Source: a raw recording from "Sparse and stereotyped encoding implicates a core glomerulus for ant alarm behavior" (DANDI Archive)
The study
The authors image odour-evoked calcium signals in the antennal lobe, the first smell centre of the brain, in living clonal raider ants (Ooceraea biroi). They give alarm pheromones, general odorants or paraffin oil (negative control), to ask how alarm pheromones are represented across glomeruli and how alike this is between individuals.

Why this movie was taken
It is one recording of many, from the unilateral alarm pheromone set, and was not chosen for what it shows. A worker 92-99 days into adulthood receives the alarm pheromone 4-methyl-3-hexanol (48%) from 2.3 to 7.3 s. GCaMP6s in olfactory sensory neuron axons brightens as calcium rises. Right antennal lobe; up is lateral, right is anterior, though the picture may be rotated or mirrored. Left panel: fluorescence, dim planes brightened. Right panel: largest dF/F among planes against the first two volumes, black 0% or less to white +240%; falls are not shown, and movement or depth drift can cause speckle, patches or bright edges. Maximum projection of 8 planes (35-140 µm deep, 15 µm apart), so depth is lost; sideways shifts corrected, bleaching not. 40 volumes, about 1.2 s apart, 0-47.18 s; 0.385 µm per pixel.

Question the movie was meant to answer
Does fluorescence in the antennal lobe change around the odour pulse, and if so where, when and for how long?

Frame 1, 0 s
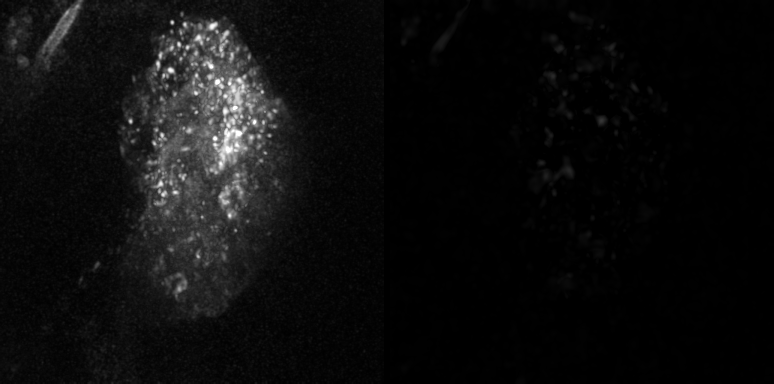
The antennal lobe here is at rest, with no odour yet delivered. It is where the axons of olfactory sensory neurons, running in from the antenna, end in glomeruli and synapse onto projection neurons and local interneurons. In insects generally, neurons sharing a receptor converge on the same glomerulus, so an odour's identity becomes a pattern of active glomeruli; clonal raider ants have roughly 500. GCaMP6s sits only in the sensory axons, so the movie reports the input to the lobe, not its output. When odour opens receptor channels on the antenna, spikes reach the terminals, calcium enters through voltage-gated channels and drives transmitter release, and GCaMP6s brightens.

The test is whether 4-methyl-3-hexanol, an alarm pheromone, recruits many glomeruli or a select few, and how long their calcium stays high.

Resting fluorescence already outlines the lobe, with faint, rounded neuropil and many bright puncta clustered toward its lateral part. The puncta may be axon varicosities, calcium-loaded or indicator-rich terminals, or autofluorescent granules; brightness alone does not show activity. The dF/F map is nearly black, as expected because this volume is part of its own baseline, and its faint specks fit small movements or noise better than an organised glomerular response.

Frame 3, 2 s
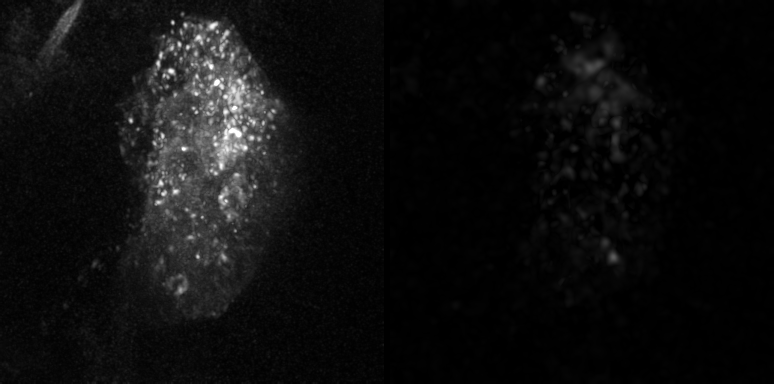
The antennal lobe is at the edge of its response window: at about 1.2 s per volume, this one starts near 2.4 s, just after the pheromone valve opened. A weak, diffuse rise now spans the lateral neuropil, with a smaller spot nearer the medial end. This could be the first calcium entering sensory terminals, since receptor opening, spiking and GCaMP6s rise fit within a few hundred milliseconds, but odour must also travel to the antenna.

Tissue movement is at least as likely. Fine speckle appears across the whole lobe, and the puncta and the ring-like structure midway along it have changed appearance, as if the brain shifted in depth. This is also the first volume outside the baseline, so the map is no longer held near zero by construction. Real glomerular input should strengthen in the same compact, rounded places over the next volumes, whereas a shift should flicker or leave edges. No glomerulus can yet be called responsive.

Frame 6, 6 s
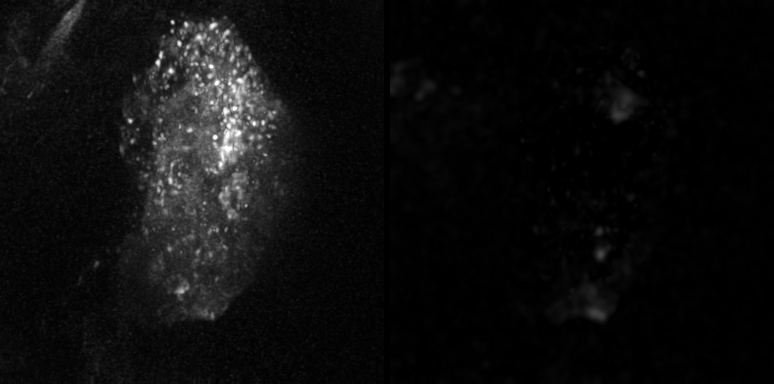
The sensory axons are probably just beginning to respond, nearly 4 s after the valve opened. Two patches rise for the first time: a faint, elongated one of roughly +25 to +40% inside the lateral half of the lobe, toward its anterior side, and a broader one at the medial end, where the fluorescence itself also brightens.

Before this, the brain moved. The diffuse lateral rise did not strengthen. Instead, compact spots appeared in the lateral and middle lobe, held for two volumes and vanished together by 6 s with the odour still on. Their loss coincides with the puncta returning to nearly their starting pattern, so those spots were probably structures carried into the imaged planes by a depth shift, perhaps from a muscle contraction, and not activated terminals.

Because the tissue is now close to its baseline position, the two new patches are harder to blame on movement. Caution remains: a faint patch also rises in tissue outside the lobe, where no glomeruli should lie, and the medial one reaches the lobe's edge. A true glomerular input should grow in the same places over the next volumes. A delay of this length is too long for receptor opening and spiking alone, so travel of the odour from valve to antenna probably accounts for most of it.

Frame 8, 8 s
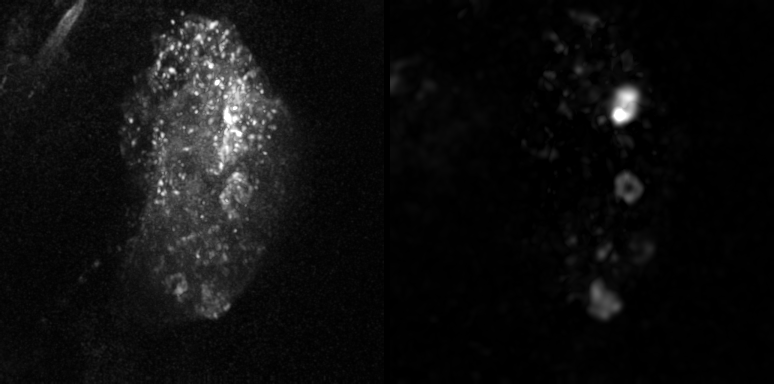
The sensory axons are now giving a clear glomerular response, and it is selective. In the volume that begins as the valve closes, calcium jumps in a tight pair of rounded bodies inside the lateral half of the lobe, toward its anterior side, probably neighbouring glomeruli, reaching about +125 to +150%. It climbs further by 8 s, when the more medial member reaches the map's +240% ceiling. A ring midway along the lobe appears for the first time and doubles between these volumes, and the medial-end patch sharpens into a lobed body and strengthens. Most neuropil stays dark; a few faint patches in the medial half are too weak to separate from movement.

The ring overlies the ring-like structure seen at rest. In honeybees, sensory axons branch mainly in a glomerulus's outer region (PMC4148592), and the same arrangement here would explain its darker core. Stable shapes that strengthen together, and that brighten in the fluorescence as well, fit calcium entry better than movement, although scattered lateral speckle shows that the tissue still shifts.

The steepest rise comes around and just after valve closure at 7.3 s, probably because odour arrives late and lingers at the antenna, with slow GCaMP6s kinetics contributing.

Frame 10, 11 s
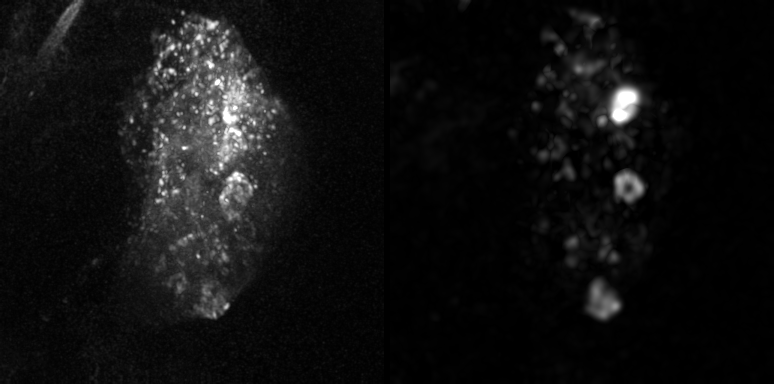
The sensory axons are still driving the same few glomeruli more than 3 s after the valve closed. In the bright pair, the dimmer, more lateral member catches up by about 10 s; both then saturate the map, so any further rise is hidden. The ring brightens at each volume, doubling from 8 to 11 s, and the medial patch strengthens more modestly, each keeping its shape.

GCaMP6s's slow decay can prolong a signal but does not easily explain a continuing rise. The receptor neurons are therefore probably still firing, with odour lingering at the antenna, or calcium is accumulating in their terminals. The ring and the medial patch also brighten plainly in the fluorescence itself while neighbouring neuropil hardly changes, as calcium entry predicts; a small focus shift may add to this.

Many small, irregular spots also strengthen among the puncta by 11 s. Their scatter fits depth drift better than broad recruitment, though weak inputs remain possible.

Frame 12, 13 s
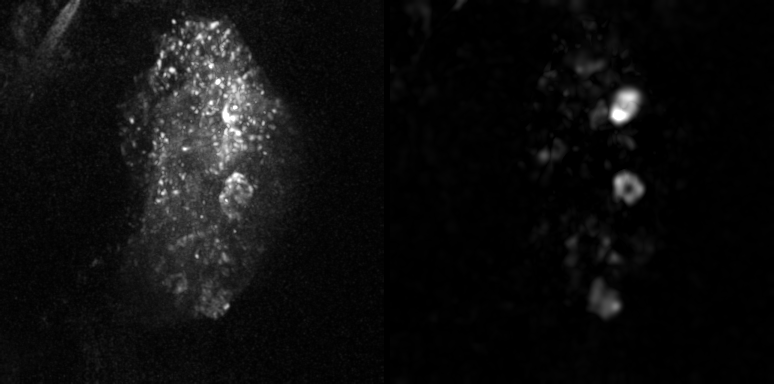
The sensory axons still hold calcium high in the same few glomeruli about 6 s after the valve closed, and no orderly decay can be read yet. At 12 s the pair remains saturated and the ring slips slightly, while the medial-end patch loses about a third of its rise. By 13 s the more lateral member of the pair has fallen below the map's ceiling, to about +175%, while its neighbour still saturates and the ring holds steady.

Different receptor sensitivities could stagger a decay in this way as odour thins at the antenna, but movement is the likelier cause of the lateral member's drop. Most scattered spots among the puncta collapse together in that same volume, and the puncta shift back toward their starting pattern. Saturation could also hide a decline in its partner. The medial patch's loss comes before this shift, so calcium clearance may be starting there.

The pair, ring and medial patch keep their places through the shift, which supports real glomerular calcium.

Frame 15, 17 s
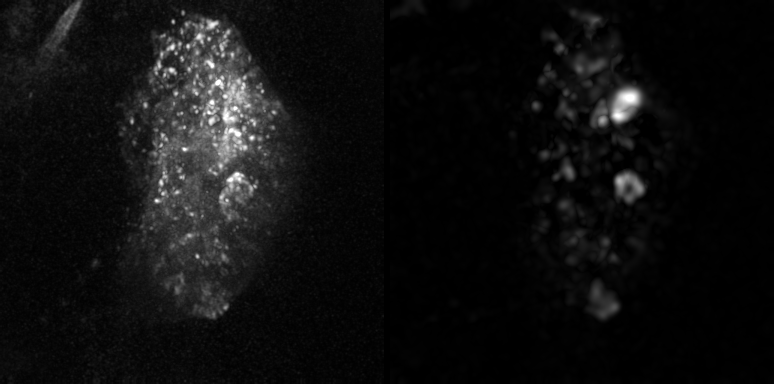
The sensory axons are still holding calcium high in the same few glomeruli, nearly 10 s after the valve closed. The pair stays near the top of the map and the ring, after a dip at 15 s, is about as bright as at 13 s. The medial-end patch is the exception: by 16-17 s it is at roughly half its 11 s level. GCaMP6s usually loses much of its signal within a few seconds once firing stops, so the receptor neurons of the pair and ring are probably still driven by lingering odour, although slow calcium clearance from the terminals could contribute. The medial patch's terminals may be losing drive sooner, though its depth may also have changed.

The pair's lateral member recovers at 15 s, dips at 16 s and brightens again by 17 s, when its partner has finally dimmed. Such alternation fits small focus shifts better than separate decays.

Scattered spots return across much of the lobe at 16-17 s as the puncta change, again favouring drift. A dim body just posterior to the pair keeps its place throughout and may be a weakly driven glomerulus, but the small spot newly bright within it could be a drifting punctum.

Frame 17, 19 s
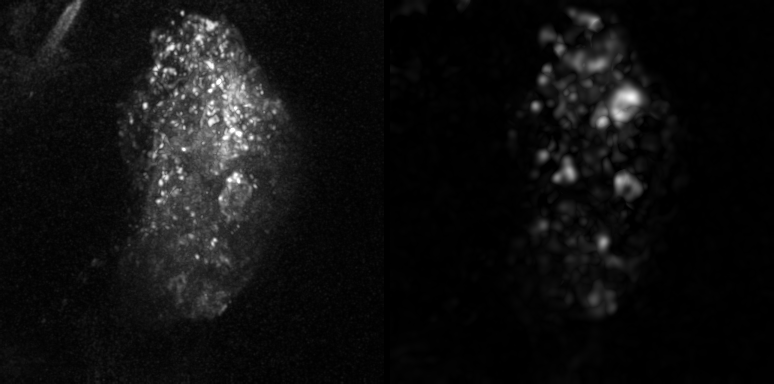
The sensory axons still hold calcium in the responsive glomeruli about 12 s after the valve closed, and the brain is probably drifting further from its starting depth. The pair's lateral member stays near +190 to +200% through 18-19 s, while its medial partner slides from about +170 to +150%. The ring dips at 19 s, and the medial-end patch breaks into faint remnants. A decline in only some of these could mean that receptor drive is ending unevenly and terminals are clearing calcium.

Depth drift is an equally serious explanation, because many other spots strengthen over the same interval: at the lateral tip, along the posterior side and in a three-lobed body posterior to the ring. The puncta and medial neuropil change texture too. Late recruitment by lingering odour is possible, but so scattered a gain alongside these losses favours drift.

The pair now looks more like one hollow-centred body, so it could be a single glomerulus with a bright rind. Beside it, the small spot brightens as its surrounding body fades a little, which supports a drifting punctum.

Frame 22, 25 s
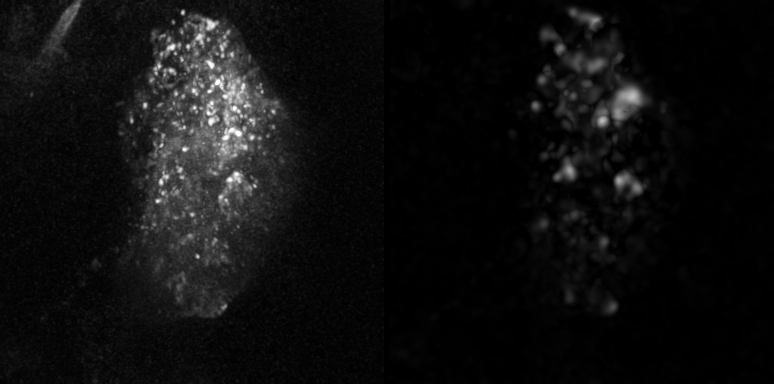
The sensory axons' response is now fading slowly, but it has not ended about 18 s after the valve closed. From 21 to 25 s the pair's lateral member eases from about +190 to +155% and the ring loses more than a quarter of its rise, as expected if receptor drive wanes and terminals clear calcium. The puncta hold much the same pattern over these volumes, so the tissue is fairly still in depth and the decline is more likely to be real than earlier dips. So slow a fall suggests that lingering odour still excites the receptor neurons weakly, or that clearance is slow. Bleaching or a little drift may add to it, since many scattered spots also dim by 25 s.

The pair separates again, with its lateral member brightest and its medial partner lower. This weakens my reading of one hollow glomerulus and again favours two neighbours, although drift could create the difference.

The medial-end patch regains its lobed shape at 21 s without brightening, then shrinks to a small remnant. The three-lobed body peaks near 22-23 s and fades with the others. It overlies clustered resting puncta, so drift remains likelier than late recruitment, though its stable shape keeps a weak glomerular response possible.

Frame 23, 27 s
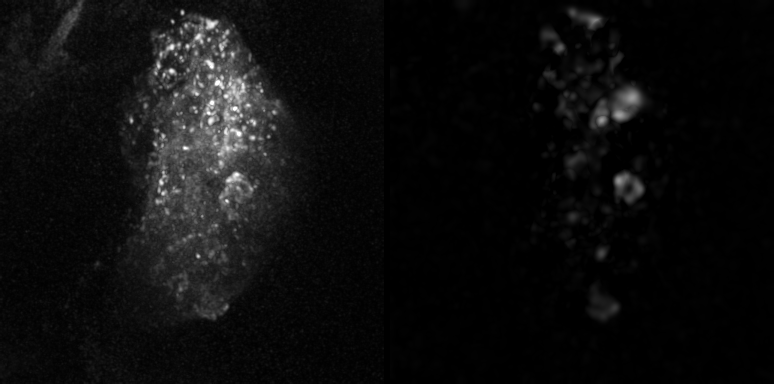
The sensory axons still hold raised calcium in the same few glomeruli about 19 s after the valve closed. The tissue appears to have shifted back in depth: the resting ring is crisp again, and the scattered puncta have changed together. With that shift, most scattered spots fade and the three-lobed body collapses to a dim smear. The ring closes into a complete rind around its dark core at unchanged overall strength, and the lobed medial-end patch returns faintly.

This separates drift from response better than before. The three-lobed body was probably drift, and the medial patch's shrinkage by 25 s was at least partly loss of focus. Even with its shape restored, though, the medial patch is now well below its earlier brightness, so its calcium has probably fallen. The pair's lateral member drops by about a quarter in this one volume while its medial partner holds, so the two nearly match; the partner's faster fading was probably drift too.

The small spot beside the pair stays fixed inside its dim body, leaving a weakly driven glomerulus plausible. Such persistence fits lingering odour or slow calcium clearance; this movie cannot tell which.

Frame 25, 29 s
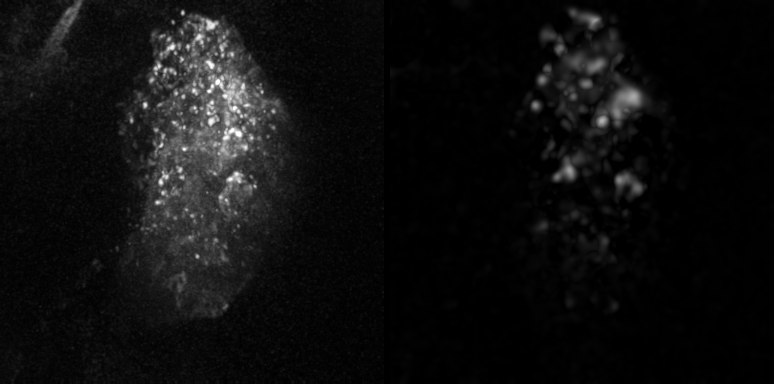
The sensory axons of the responsive glomeruli still hold calcium above baseline about 22 s after the valve closed, but most of the change here is probably the brain shifting in depth again. Between 28 and 29 s the three-lobed body posterior to the ring returns in its earlier shape, and scattered spots strengthen through the lateral lobe. Meanwhile the ring opens on its medial side and the medial-end patch nearly vanishes, much as at 19-25 s. The resting puncta and medial neuropil change with them. Such opposite changes, reversing together, fit the tissue moving between two depths better than fresh receptor firing, with no new odour given.

The medial patch's further loss in these volumes therefore cannot be read as calcium clearance. The pair blurs into one broad body whose two ends move in opposite directions: the lateral part brightens slightly, to about +135%, while the medial part dims. Neither change is a safe measure of calcium, and across this shift the pair shows no clear net decline. The small spot persists while its surrounding body fades, so the two probably lie at different depths and the spot is a poor guide to that body's activity.

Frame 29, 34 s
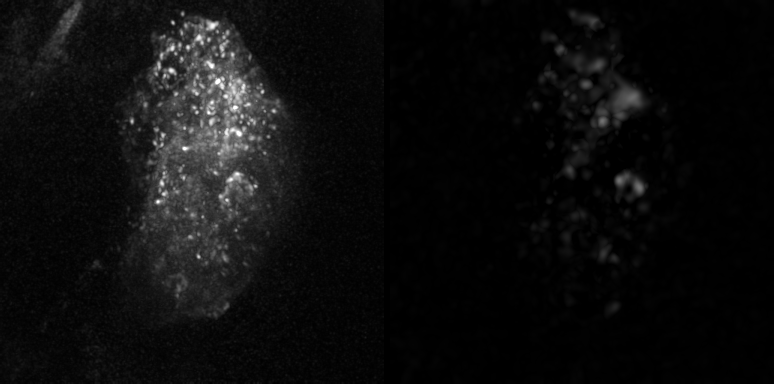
The sensory axons' calcium is still draining from the responsive glomeruli, though drift makes the course uneven. The pair's lateral part holds near +140% from 29 to 31 s, begins to dim at 33 s and drops by about a third within one volume to a dim, diffuse patch at 34 s, almost 27 s after the valve closed. That sudden drop coincides with a depth shift. A fairer comparison is with 27 s, when the tissue lay at a similar depth: since then both the pair's lateral part and the ring have lost about 30%. Falling receptor drive and calcium clearance probably contribute, though bleaching and focus could exaggerate the loss.

Drift dominates elsewhere. Scattered spots and the three-lobed body brighten slowly to 33 s, then collapse within one volume as the resting puncta rearrange and the ring regains a nearly complete rind. This repeats the switch near 27 s and strengthens the case against late recruitment. The small spot beside the pair follows the drifting group, so its signal is probably mostly punctum movement.

The ring's brightest rind now about matches the pair, but its sharper focus prevents a fair comparison of their clearance. The medial-end patch barely returns, so its response has probably weakened too.

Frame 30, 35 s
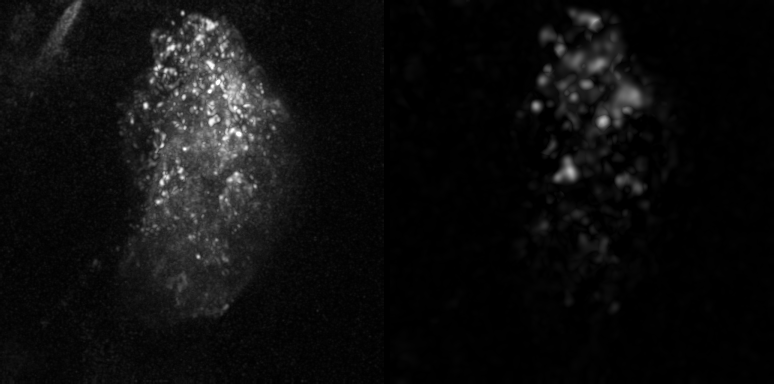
The brain has probably shifted back in depth, so little of this change reports new activity in the sensory axons. Within one volume the three-lobed body returns in its earlier shape, the small spot beside the pair and many spots in the lateral lobe strengthen, and the ring dims to a broken arc as its resting outline blurs. This is the 34 s switch in reverse. With no new odour given, opposite changes this abrupt fit tissue moving between two depths better than some terminals firing while others clear calcium.

The ring and pair about matched at 34 s; now the ring falls behind, so their relative brightness depends on focus and says little about which terminals clear calcium faster.

The pair remains a diffuse patch but brightens by about a quarter, so it too is affected by the shift and its level in any one volume is a poor measure of calcium. At this depth it is still below its 29-31 s level, so the slow fade continues. Some residual signal probably persists there almost 28 s after the valve closed, although a depth offset from baseline could contribute.

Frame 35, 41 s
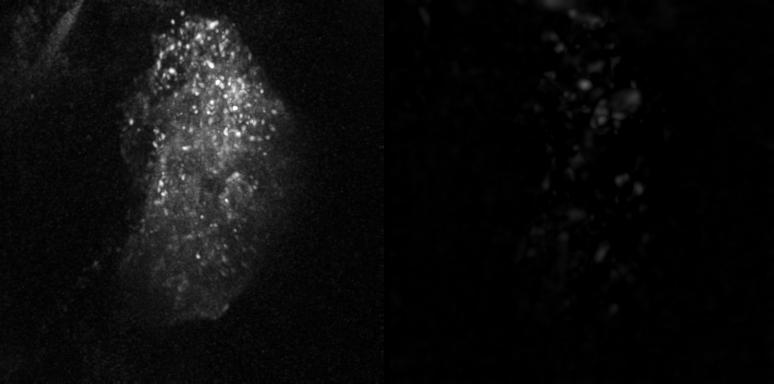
The sensory axons' pheromone response has probably decayed close to baseline by 41 s, almost 34 s after the valve closed. Through 40 s the scattered spots and three-lobed body only flicker together, dipping at 38 s and rebounding at 39 s, as small depth movements would produce. Against that flicker the ring shrinks to two or three small spots from about 36 s, and both ring and pair are lower by 40 s, the pair's lateral part near +60%, while the small spot beside the pair stays bright. That loss comes before the next depth switch, so it is not explained by it.

By 41 s the brain has shifted again: the resting puncta rearrange, the three-lobed body disappears and the lateral spots collapse. At 27 and 34 s such switches restored the ring's bright rind. This time its resting outline is visible, yet only two small spots rise there, so its terminals have probably cleared most of their calcium. A patch beyond the lateral tip suggests that this shift is not identical, which weakens the comparison.

The pair persists as a faint rounded body beside the dim, segmented one. It may hold a trace of residual calcium, but a signal this weak could equally be a positional mismatch with baseline.

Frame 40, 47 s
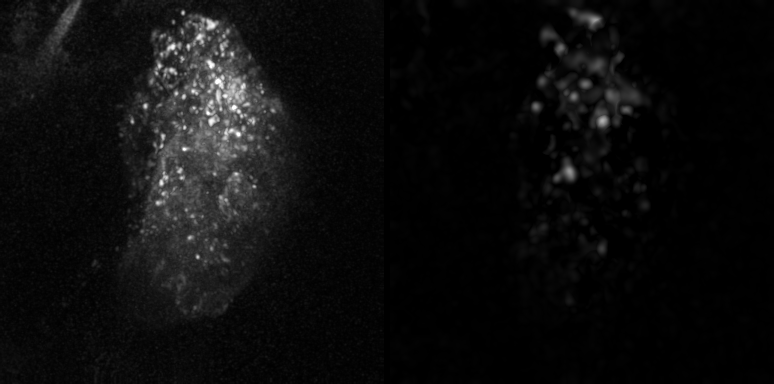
The sensory axons show no new pheromone response, and what remains is probably near baseline 35-40 s after the valve closed. From 42 to 46 s the resting ring keeps its outline, yet only the two small spots rise there. That the bright rind stays absent for several volumes supports the view that its terminals have cleared most of their calcium. The pair's faint patch, near +45 to +50%, broadens slightly by 45 s and stops declining. With no odour given, this plateau fits a positional mismatch with baseline better than continued firing, though a trace of residual calcium is possible. The dim, segmented body beside it is about as bright as at 13-16 s and has not decayed with the others, so it is probably such a mismatch too, not a weakly driven glomerulus.

At 47 s the three-lobed body, the small spot beside the pair and many lateral spots return within one volume as the puncta rearrange: the familiar depth switch, not recruitment.

Overall, the movie supports a selective input to the pair, the ring and the medial patch. It probably begins near 6 s, becomes clear around valve closure, peaks over the next several seconds and fades over roughly half a minute, the medial patch soonest, with drift blurring its exact end.

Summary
Olfactory sensory axons bring odour signals from the antenna to glomeruli in the antennal lobe. Spikes open calcium channels in their terminals, and GCaMP6s reports that calcium, so this movie shows the lobe's input, not its output. Early in the pulse (2.3-7.3 s) only tissue movement stood out; at 6 s, with the tissue back near its starting depth, faint rises at the later sites probably mark the onset. By 7-8 s a tight pair of bodies in the lateral half of the lobe, toward its anterior side, brightened strongly, with a ring midway along the lobe and a weaker medial-end patch. The pair saturated the map by about 10 s and stayed near its top to about 17 s. The medial patch was at about half its peak by 16-17 s; the pair and ring faded slowly from about 20 s. The pair was dim and diffuse by 34 s, and the ring had shrunk to small spots by 36-40 s. Lingering odour, slow calcium clearance and indicator decay could all prolong the response. Repeated depth shifts made the three-lobed body and scattered puncta appear and vanish, probably without new firing.

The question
Largely answered. Fluorescence does change around the pulse, and the change is selective: the pair, the ring and the medial patch, with most neuropil showing no reliable rise. A second trial of this ant with the same odour raised the same three sites, clearly from 7 s, so they are not accidents of movement; the three-lobed body gave no such response there. Sparse coding of alarm pheromones is also reported for other workers of this species (PMC11265976). The response is clear by 7-8 s, strongest around 10-17 s (11 s shows it best) and close to baseline by about 41 s. Four other alarm pheromone recordings, two from this ant, show the same lag of about 4-6 s after the valve opens, which points to odour delivery and not to a slow glomerular process. The true peak is hidden by saturation, and drift blurs the end. No paraffin oil trial was compared, so odour specificity is not proved, and falls or weak inputs could be missed.

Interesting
1. Calcium in the pair long outlasts the pulse. Receptor neurons may keep firing, or terminals may clear calcium slowly. I am fairly sure of the persistence, since responses also outlast the pulse by many seconds in two other ants, one of them with little drift, but unsure of its cause. GCaMP6s alone decays in about 0.7 s after brief firing in mouse sensory neurons (PMC5898788), too fast to explain it. Antennal recordings alongside an odour sensor at the antenna, with pulses of varied length, would separate the two.

2. The ring brightens around a darker core, which could mean that sensory terminals occupy a glomerulus's rind, as axons do mainly in honeybees (PMC4148592). Moderately sure: the core persists across volumes and recurs in other trials of this ant, but focus alters the ring's outline and brightness. Single-plane stacks with synaptic and glial staining would test it.

3. The pair may be two neighbouring glomeruli with similar tuning, perhaps receiving neurons with related receptors, or one hollow glomerulus. I have low confidence: the two-ended shape recurs in the second trial, but there the lateral end fades first, whereas here the medial end does, so their relative timing is probably set by focus. Anatomical reconstruction, plus dilution series and related alcohols or ketones during motion-corrected volumetric imaging, could show whether the two halves ever respond independently.

